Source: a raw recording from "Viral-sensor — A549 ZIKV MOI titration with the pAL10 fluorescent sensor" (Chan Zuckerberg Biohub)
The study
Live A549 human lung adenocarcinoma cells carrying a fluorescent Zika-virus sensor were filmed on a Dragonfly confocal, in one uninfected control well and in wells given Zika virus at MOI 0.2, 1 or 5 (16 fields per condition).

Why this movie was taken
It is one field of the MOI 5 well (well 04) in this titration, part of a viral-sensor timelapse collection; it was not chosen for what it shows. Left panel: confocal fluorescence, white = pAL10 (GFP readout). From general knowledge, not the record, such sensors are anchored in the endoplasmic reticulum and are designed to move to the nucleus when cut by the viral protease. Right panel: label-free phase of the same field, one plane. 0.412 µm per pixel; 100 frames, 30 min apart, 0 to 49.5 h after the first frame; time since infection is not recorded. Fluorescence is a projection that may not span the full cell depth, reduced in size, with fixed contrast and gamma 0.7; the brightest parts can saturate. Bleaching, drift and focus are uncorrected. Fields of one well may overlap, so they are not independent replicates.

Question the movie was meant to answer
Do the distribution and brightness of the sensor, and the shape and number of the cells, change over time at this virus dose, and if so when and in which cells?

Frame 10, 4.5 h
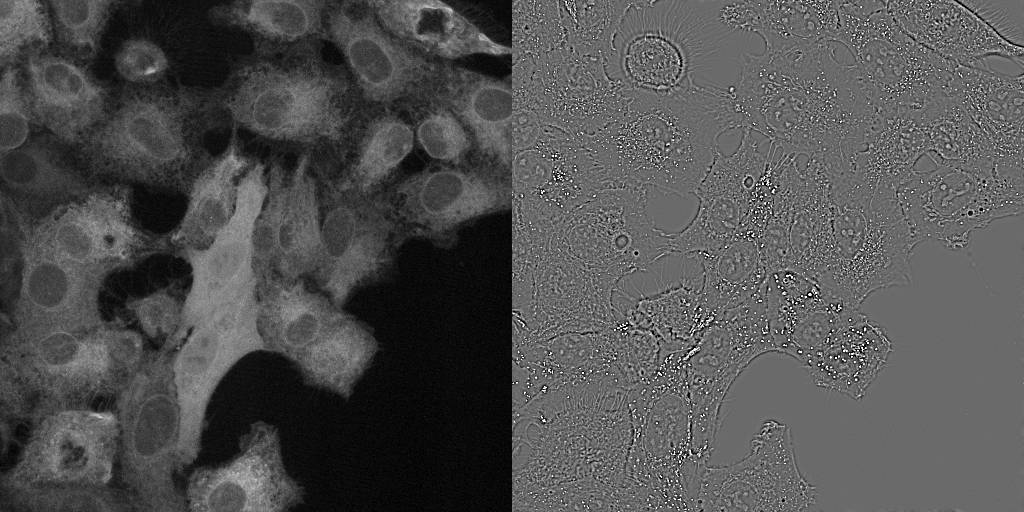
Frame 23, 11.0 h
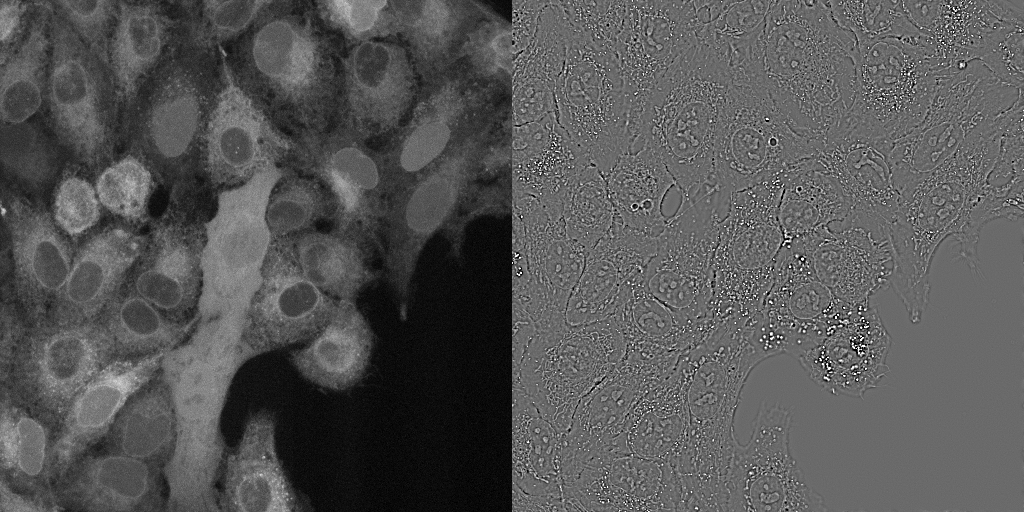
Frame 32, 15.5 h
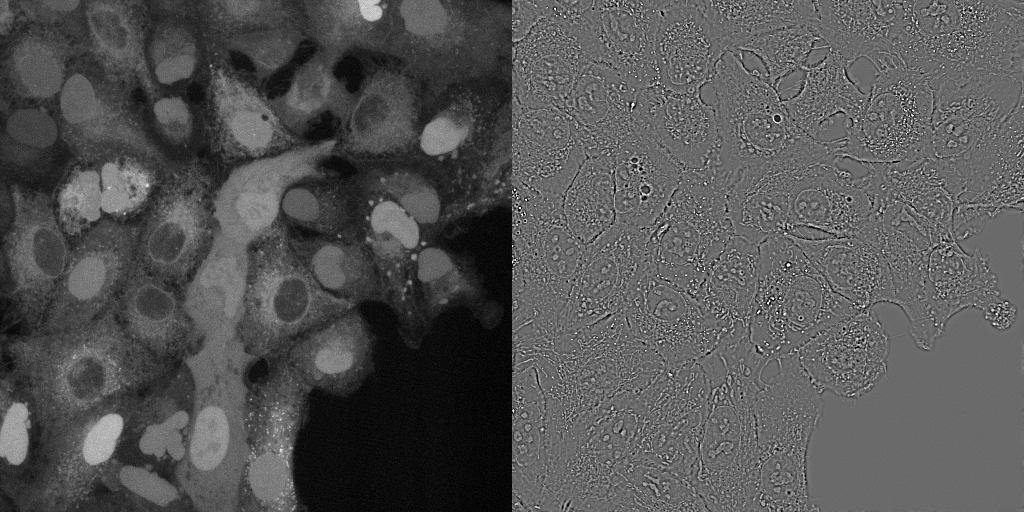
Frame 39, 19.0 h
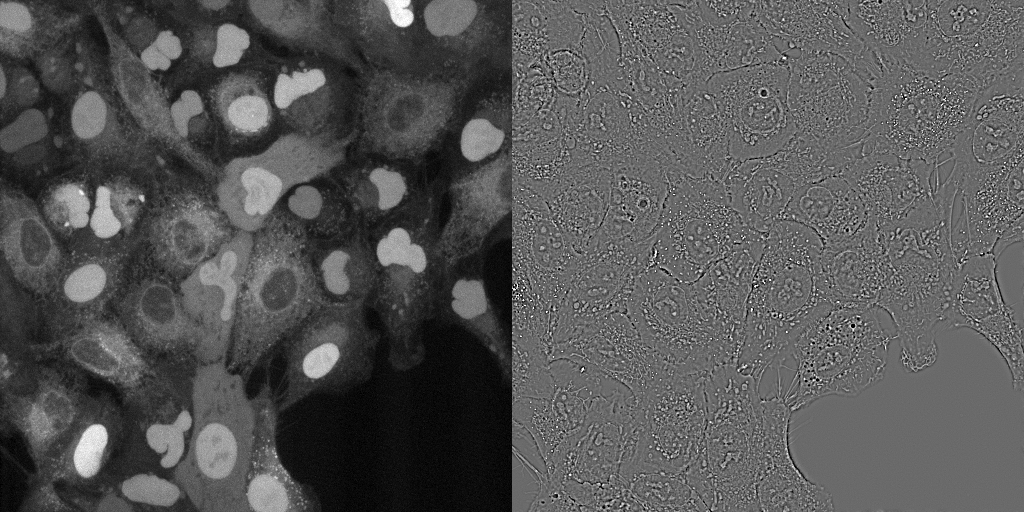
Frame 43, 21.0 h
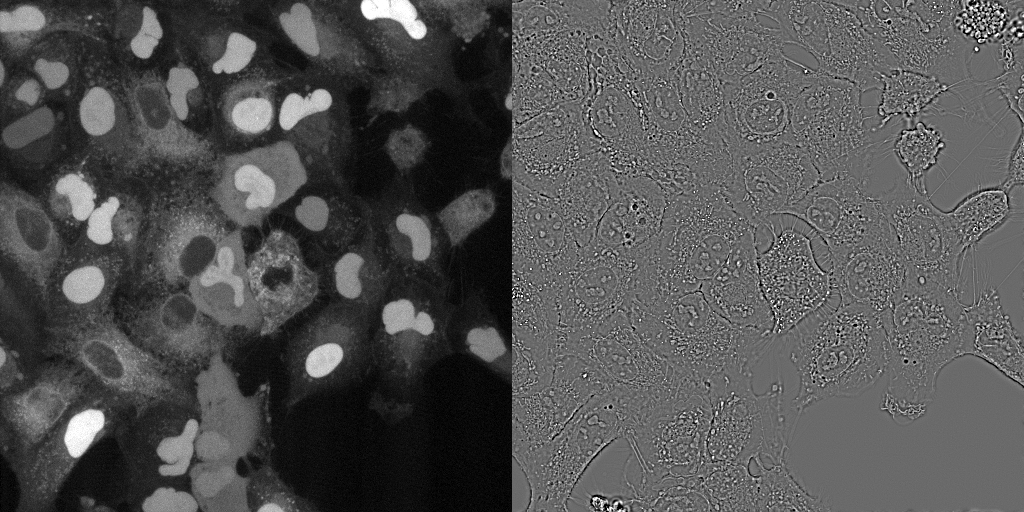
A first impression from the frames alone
The cells that stay tethered appear to form one family over three generations. Seen: the ring-shaped mitotic cell at 4.0 h yields two adjoining nuclei that stay dim and rimmed. Following positions, one becomes the cell beside the Y-shaped nucleus, then the strap cell that divides at 42.5-43 h. The other divides at 31.5-32.5 h. Their descendants are still dim and rimmed at about 44-46.5 h, while roughly three in four nuclei had converted by 19 h. Inference: the persistent unconverted state may be inherited through division, as from an uninfected founder, a resistant clone, silenced sensor cleavage, or shared antiviral priming. The summary treats these as scattered cells, so a common ancestor would change that reading.

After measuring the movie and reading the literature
One unconverted cell family, but several unconverted founders
In a dish given Zika virus, one cell seen dividing at 4 h left four granddaughters whose nuclei had not filled with the sensor when last clearly seen, but other unconverted cells came from different founders and some sister cells split, so this is not one family and not a fixed inherited state.

Three things speak against the first reader's claim and come first. Late unconverted cells in this field have more than one founder. Probable sisters can split. And the test that would show inheritance, ancestry against distance, was not run.

The sensor stays outside the nucleus until cut; conversion means the nucleus fills. In the MOI 5 field most cells convert from about 10 to 19 h; the one control field opened shows none at frames 60, 80 and 100.

The reported family is real. The mother dividing at 4.0 h gives A and B; A becomes the strap and divides at 42.5 h, B divides at 32.0 h. Four of four granddaughters are not converted when last clearly seen, though followed for only about 4-17 h. The ratio supports this for A (18 of 18 points below 0.8) and B (12 of 13). For B1 and B2 the measurement failed, some readings above 1, and the call rests on images; A1 and A2 read 1.49 and 3.03 just after division.

Other families behave variously. Of nine later mitoses of dim mothers in three fields of one well, six gave two daughters dim while in view, two gave daughters that both converted, and one gave a dying dim cell and a converting one. Pair C split: C2 converted near 14 h; C1 stayed dim, divided near 37 h, and both its daughters converted within about two hours. In other3, adjoining pair X split too, its birth unseen.

Scored sisters look alike in timing: six early pairs, mean gap 8.7 frames against 30.2 for random pairing, P about 0.001; without M, P 0.0045. The pairs were hand-picked and hand-timed; including X would bring the gap to about 18. Sisters share place and birth time, so this is resemblance, not heritability.

The simplest reading is that cells not showing infection go on dividing, so survivors come in families. The nearest paper opened, with a similar Zika reporter in A549 cells, shows unconverted cells mostly surviving and converted ones dying. I did not count divisions in converted cells, and saw at least two that tried. Whether dim cells are uninfected, refractory or carry a faulty sensor is untested. Projection could soften late nuclei but is unlikely to produce lasting hollow ones beside filling neighbours.

What remains new is small: a few descriptive lineages and two split pairs from one well.

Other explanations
1. Heritable or transient refractory state (about 15%). For: resemblance of the scored sisters; A and B dim beside converted neighbours. Against: split pairs C (seen born) and X (sisterhood assumed); both daughters of C1 convert.
2. Shared position or local interferon (about 12%). For: sisters adjoin; never tested formally. Against: the Y-nucleus cell, C2 and column cells touching A or B convert.
3. Faulty sensor or cleavage in a clone (about 8%). For: fits M's family, whose cells never convert. Against: it would need several clones, and does not apply to the C1 and E lines.
4. Tracking error or artefact (about 5%). For: half-hour steps, hand tracking, edge and focus losses. Against: M, A and B are continuous through their divisions.

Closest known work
- PMC5850402 (passages opened), the nearest: ER-tethered NLS-GFP Zika protease reporter in live A549 cells. Translocation first seen 8-9.5 h after infection; untranslocated cells in infected cultures mostly survive (<10% dead against about 80% of translocated cells by 40 h after translocation). Same: sensor principle, cell type, surviving unconverted cells. Different: no family trees or sister comparison in the passages read. Left as new: only the descriptive lineages of a few unconverted cells and the split pairs.
- PMC12336820 (passages opened): related reporters; translocation from about 12 h in dengue infection. No lineage in those passages.
- PMC9640912 (abstract opening only): dengue dual reporter.
- PMC9910831 (abstract opening only): transiently heritable interferon-responder fates in mouse fibroblasts; other cells, no Zika sensor.
- PMC8402812 (abstract opening only): review of infection variability.

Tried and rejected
- Automated bright-nucleus count: well-level check only; main 0 at frame 26 to 26 at frame 80, control 0-2. It misses lobed nuclei and gave false hits at frame 1 (other4: 4; main: 1).
- Edge-strip overlap matching gave 0.64-0.91 everywhere and could not discriminate.
- The bright dim-nucleus neighbours at the end of other4 are probably not sisters; not counted as a pair.
- Pairs F, X and uncertain top-left pairs were not in the permutation test; X and F are unfavourable.
- Projection and sampling: a projection not spanning the depth could let overlying ER blur a dim nucleus or soften late ones (B1, B2). It is unlikely to turn filled nuclei hollow and rimmed over many hours beside neighbours that fill in the same frames. Half-hour sampling could swap identities, and field edges truncate A2, C1 and one upper-right daughter. No averaging over cells is involved; the raw stack was not available.

